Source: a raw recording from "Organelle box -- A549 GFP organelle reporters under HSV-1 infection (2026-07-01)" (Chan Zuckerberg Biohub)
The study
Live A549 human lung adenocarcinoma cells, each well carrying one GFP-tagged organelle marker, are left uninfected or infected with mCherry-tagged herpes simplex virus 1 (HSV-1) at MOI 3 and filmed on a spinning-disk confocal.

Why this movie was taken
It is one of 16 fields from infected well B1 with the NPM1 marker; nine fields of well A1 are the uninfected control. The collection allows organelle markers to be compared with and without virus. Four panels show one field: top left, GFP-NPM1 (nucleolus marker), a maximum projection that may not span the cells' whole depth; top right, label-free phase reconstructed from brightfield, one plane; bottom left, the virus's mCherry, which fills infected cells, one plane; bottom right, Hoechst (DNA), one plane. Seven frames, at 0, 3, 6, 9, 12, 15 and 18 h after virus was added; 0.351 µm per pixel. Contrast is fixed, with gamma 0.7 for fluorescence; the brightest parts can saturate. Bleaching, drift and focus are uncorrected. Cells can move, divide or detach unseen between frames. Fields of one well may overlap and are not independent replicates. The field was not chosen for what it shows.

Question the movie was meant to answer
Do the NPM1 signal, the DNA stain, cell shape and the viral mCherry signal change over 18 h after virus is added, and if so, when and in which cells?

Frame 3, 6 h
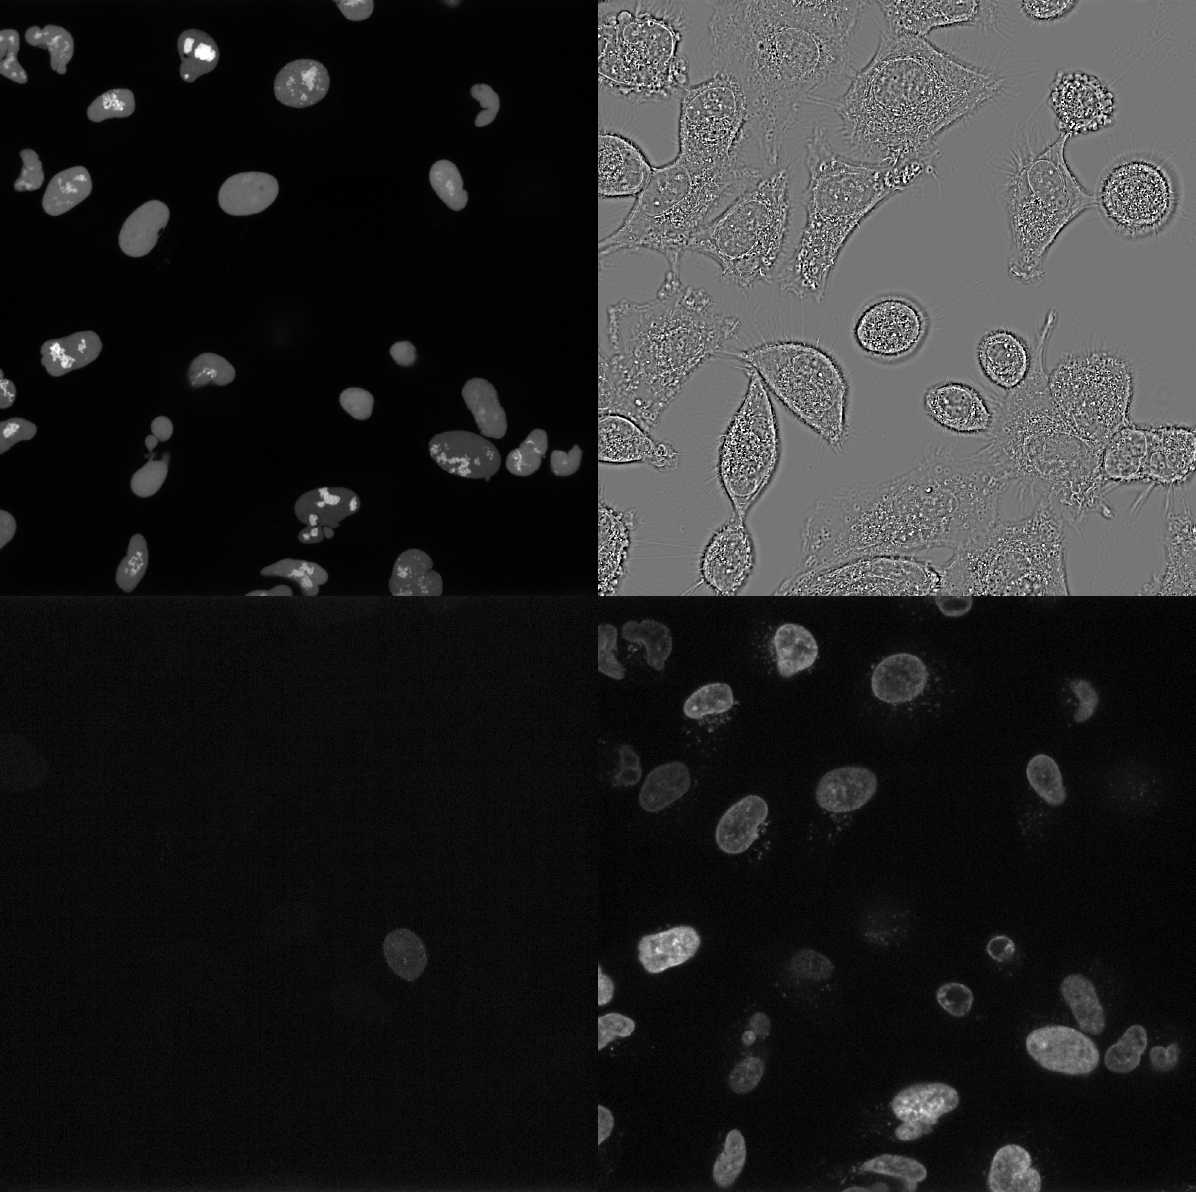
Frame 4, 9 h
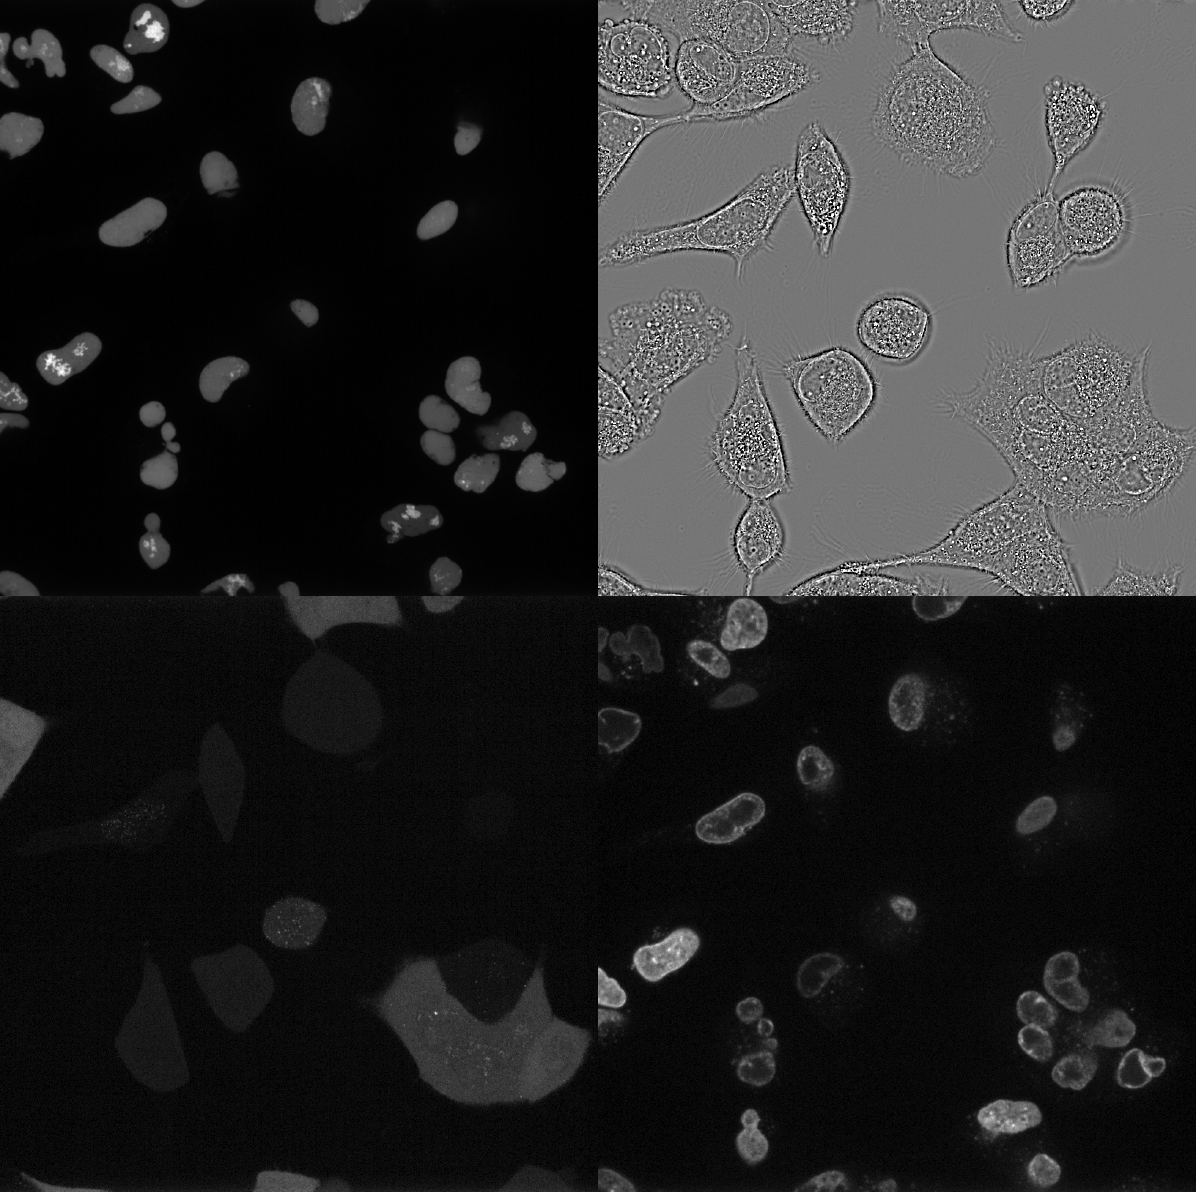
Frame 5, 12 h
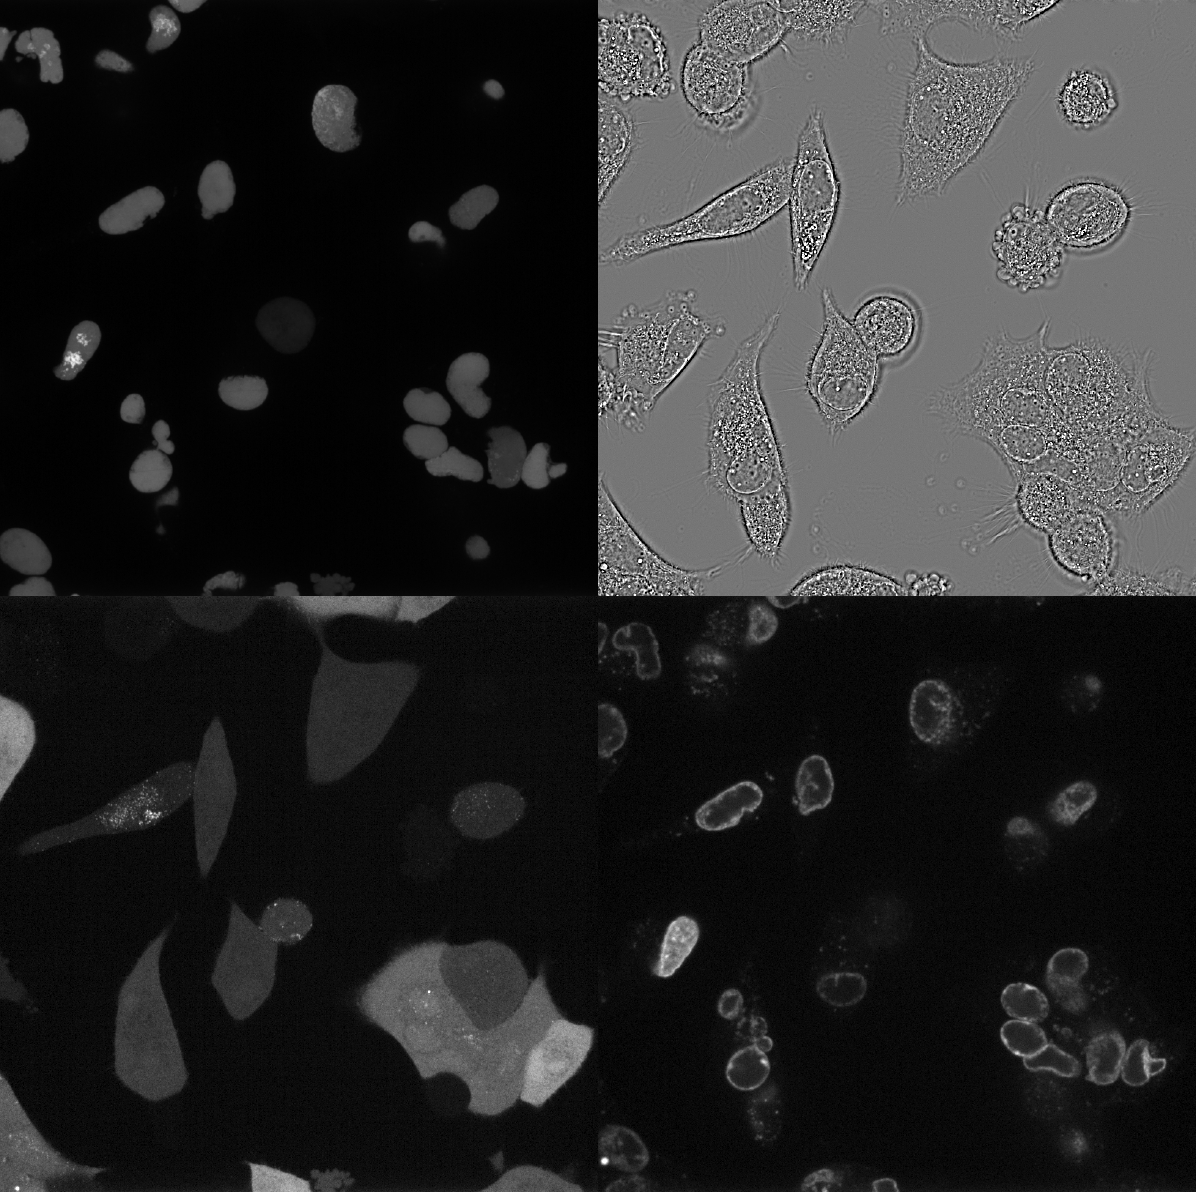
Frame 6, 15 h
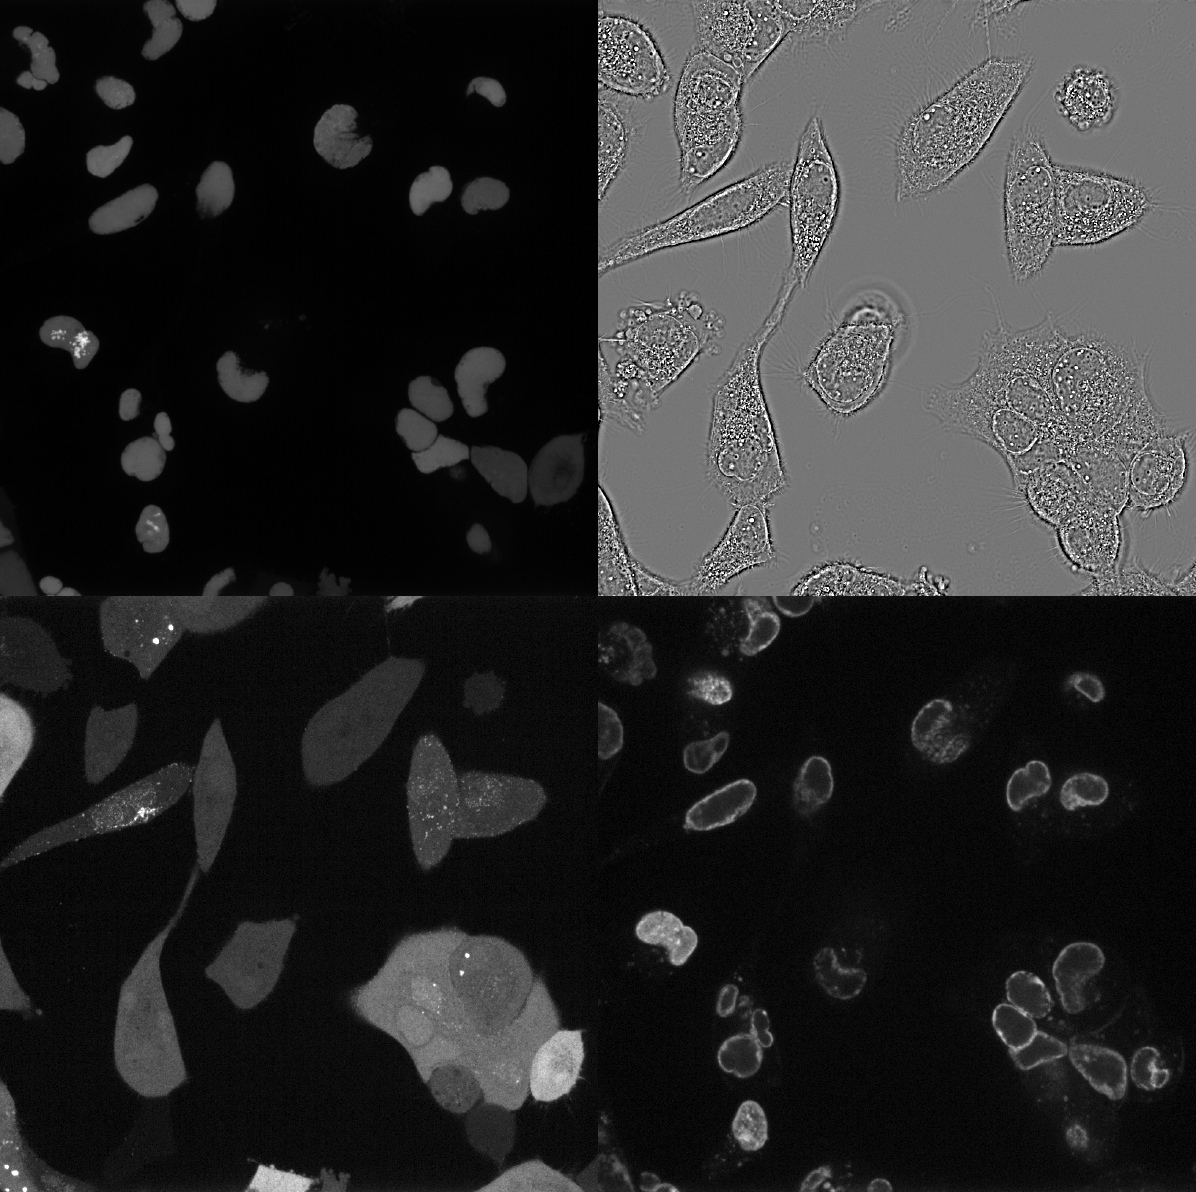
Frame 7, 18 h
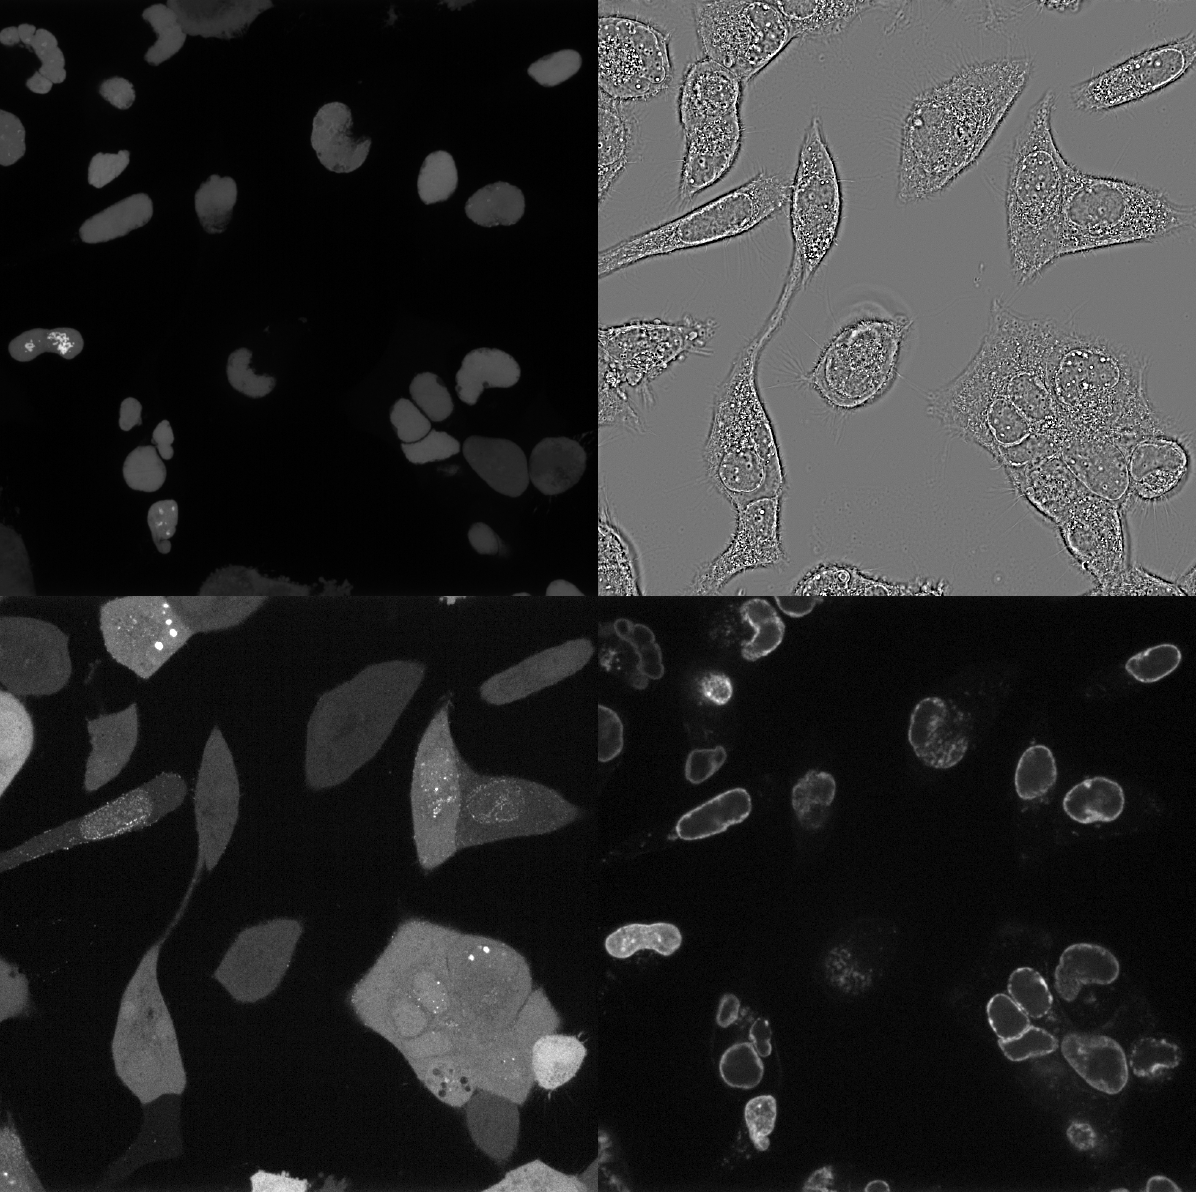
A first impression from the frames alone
Apparent virus-driven fusion that bypasses a cell almost surrounded by the fused mass. Seen: several nuclei lie in nearly even mCherry from 9 h, including one still nucleolated nucleus. The kidney-nucleus cell keeps a sharp dark outline at 9-15 h and nearly matches the mass in mCherry only by 18 h. The notes record leaked NPM1 in the mass on both sides of it but not in its cytoplasm. The nuclei of the mass pack together with flattened Hoechst rims. Known: wild-type HSV-1 usually fuses few cells, while syncytial variants fuse many. Inference: fusion is partial and some cells resist it despite long contact, perhaps through surface receptor level, infection stage or superinfection block. Overlap or synchronous independent infection remains possible. Two independent reporters (viral mCherry and leaked NPM1) disagreeing about the same cell is an unusually useful test.

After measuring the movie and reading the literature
Virus-driven cell merger leaves one neighbour separate
In one cluster of lung cancer cells infected with herpes simplex virus, four of six cells apparently merged between 6 and 9 hours, while a cell in a notch of the merged mass stayed separate even as its own viral red signal slowly rose to almost the same level.

HSV-1 normally restrains its fusion machinery; syncytial mutants fuse many cells. Here one cluster shows an intermediate picture. The decisive tests (membrane marker, z-stack, photobleaching, fusion-dead virus) are absent and the uninfected field has no mCherry, so fusion is inferred and its cause untested.

At 6 h six nuclei lie in the region and one is clearly mCherry-positive. At 9 h four of six share one mCherry level, 291-306 after undoing the gamma, without an internal step. Two round cells have left their places and two rimmed nuclei have joined. One of the four is still nucleolated, unexpected had it made that much reporter itself. Random sets of four positive nuclei match this well in 0.18% of draws, though the group was chosen after seeing it.

One cell sits in a notch of the mass. Its mCherry is 12-13% of the mass at 9 h, then 44-47%, 75-77% and 80-89%. Leakage is not needed: 5 of 14 other dim-starting tracks do as well or better at every later time. At 15 h its cytoplasmic GFP is slightly higher than the mass's. By 18 h leaked NPM1 has about doubled in both lobes (8.6-10.3), while the cell between is at 6.0-6.5. This is a dim, single-frame, maximum-projected signal, but projection glow would raise the spared cell rather than lower it. The reporters do not conflict: every infected cell makes mCherry, so late matching says little about fusion. The brightest cell is also separate, by mCherry and by GFP.

Evidence against deserves equal weight. NPM1 does not equalise between the mass nuclei. Another abutting cell matches the mass in mCherry at 18 h and is ambiguous in GFP. A late or narrow pore is possible. The idea that prior infection protected the cell is not supported: dispersed NPM1 at 6 h marks two of two excluded nuclei but also two of four fused.

Uniform several-nucleus domains beside cells of different mCherry occur in 3 of 3 other infected fields, all from one well; how those domains formed was not established, and one was uniform by 6 h.

The nearest paper opened, PMC5962101, reports partial HSV-1 fusion, a gB mutant that prefers uninfected partners, and nectin-1 loss from infected cells. What remains is one followed example, and a caution that equal viral reporter late in infection is not proof of fusion. The record has no paper and no strain.

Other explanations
1. Synchronous independent infection, no fusion: about 10%. For: neighbours may share dose and timing. Against: the four-way match, a nucleolated nucleus at full mCherry, and a shared NPM1 rise in both lobes.

2. Pre-existing multinucleate cell: about 6%. For: one B_1_3 mass was uniform at 6 h. Against here: separate cells at 3-6 h, one clearly mCherry+.

3. Spared cell merely above or below the mass: about 7%. Against: 12-13% of the mass's mCherry in one optical plane at 9 h, with a matching phase outline. Partial overlap at 15-18 h may raise its apparent mCherry.

4. Slow filling through a narrow pore, or late opening at 15-18 h: about 18%. For: convergence of mCherry; tagged NPM1 may cross a small pore slowly. Against: rise is ordinary, and GFP stays low.

5. Display, projection or excerpting: under 3% for the 9-12 h mCherry steps, which are within one frame and one plane and survive linearisation. The brightest cell may clip, making its ratios minima. The GFP result is more exposed: it is a few grey levels, and a maximum projection adds glow from nuclei and over the cell. That would raise, not lower, the spared cell, and distance matching was applied. If the stack missed part of the spared cell, its GFP could be understated.

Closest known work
Nearest: PMC5962101 (opened). HSV-1 fusion depends on PTP1B; syncytium defined as 3 or more nuclei; wild-type virus fuses Vero cells extensively only with salubrinal; a syncytial gB mutant prefers adjacent uninfected cells; infected cells down-regulate nectin-1. Same: HSV-1 fusion that is partial, and a known reason for infected neighbours to be spared. Differs: population counts in Vero. Left as new: only one followed A549 cluster in which a spared cell converges in viral mCherry while leaked NPM1 stays lower.

PMC12499918 (opened): syncytial gK, gB, gD variants; little entry-time fusion at high MOI except gK; superinfection exclusion somewhat independent of fusion. Population assays in Vero.

PMC4810564 (opened): exclusion of later virions by 2 h in most cells. Concerns virion entry, not cell-cell fusion.

PMC13556964 (opened): review of syncytial HSV-1; gK/UL20 restrain fusion. No spared cell in passages read.

PMC10950026 (abstract only): gD lowers nectin-1 in keratinocytes.

PMC5671993 (abstract only): HSV-1 expression onset varies by more than 3 h between cells, matching staggered mCherry.

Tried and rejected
- Leaked NPM1 before 18 h: no deficit in the spared cell at 9-15 h; slightly higher at 15 h.
- NPM1 equalisation among mass nuclei: not seen.
- Infection stage as the cause of sparing: 2 of 2 excluded against 2 of 4 fused; unsupported. My earlier draft counted only one dispersed fused nucleus; corrected.
- Border fits at 15-18 h and lines through nuclei gave meaningless widths; not used.
- 15 h mass ROIs spread 0.66-1.20, partly an ROI placed on a boundary; reported, not hidden.
- 'Reporters disagree': they are compatible, since infected cells make their own mCherry.
- Possible confusion with the round cell at (293,331) at 9 h: it was already there, mCherry-low, at 6 h.
- Automatic patch list over-split; a guide only.
- No paper found following a spared cell beside an HSV-1 syncytium; all 10 searches used, PMC only.

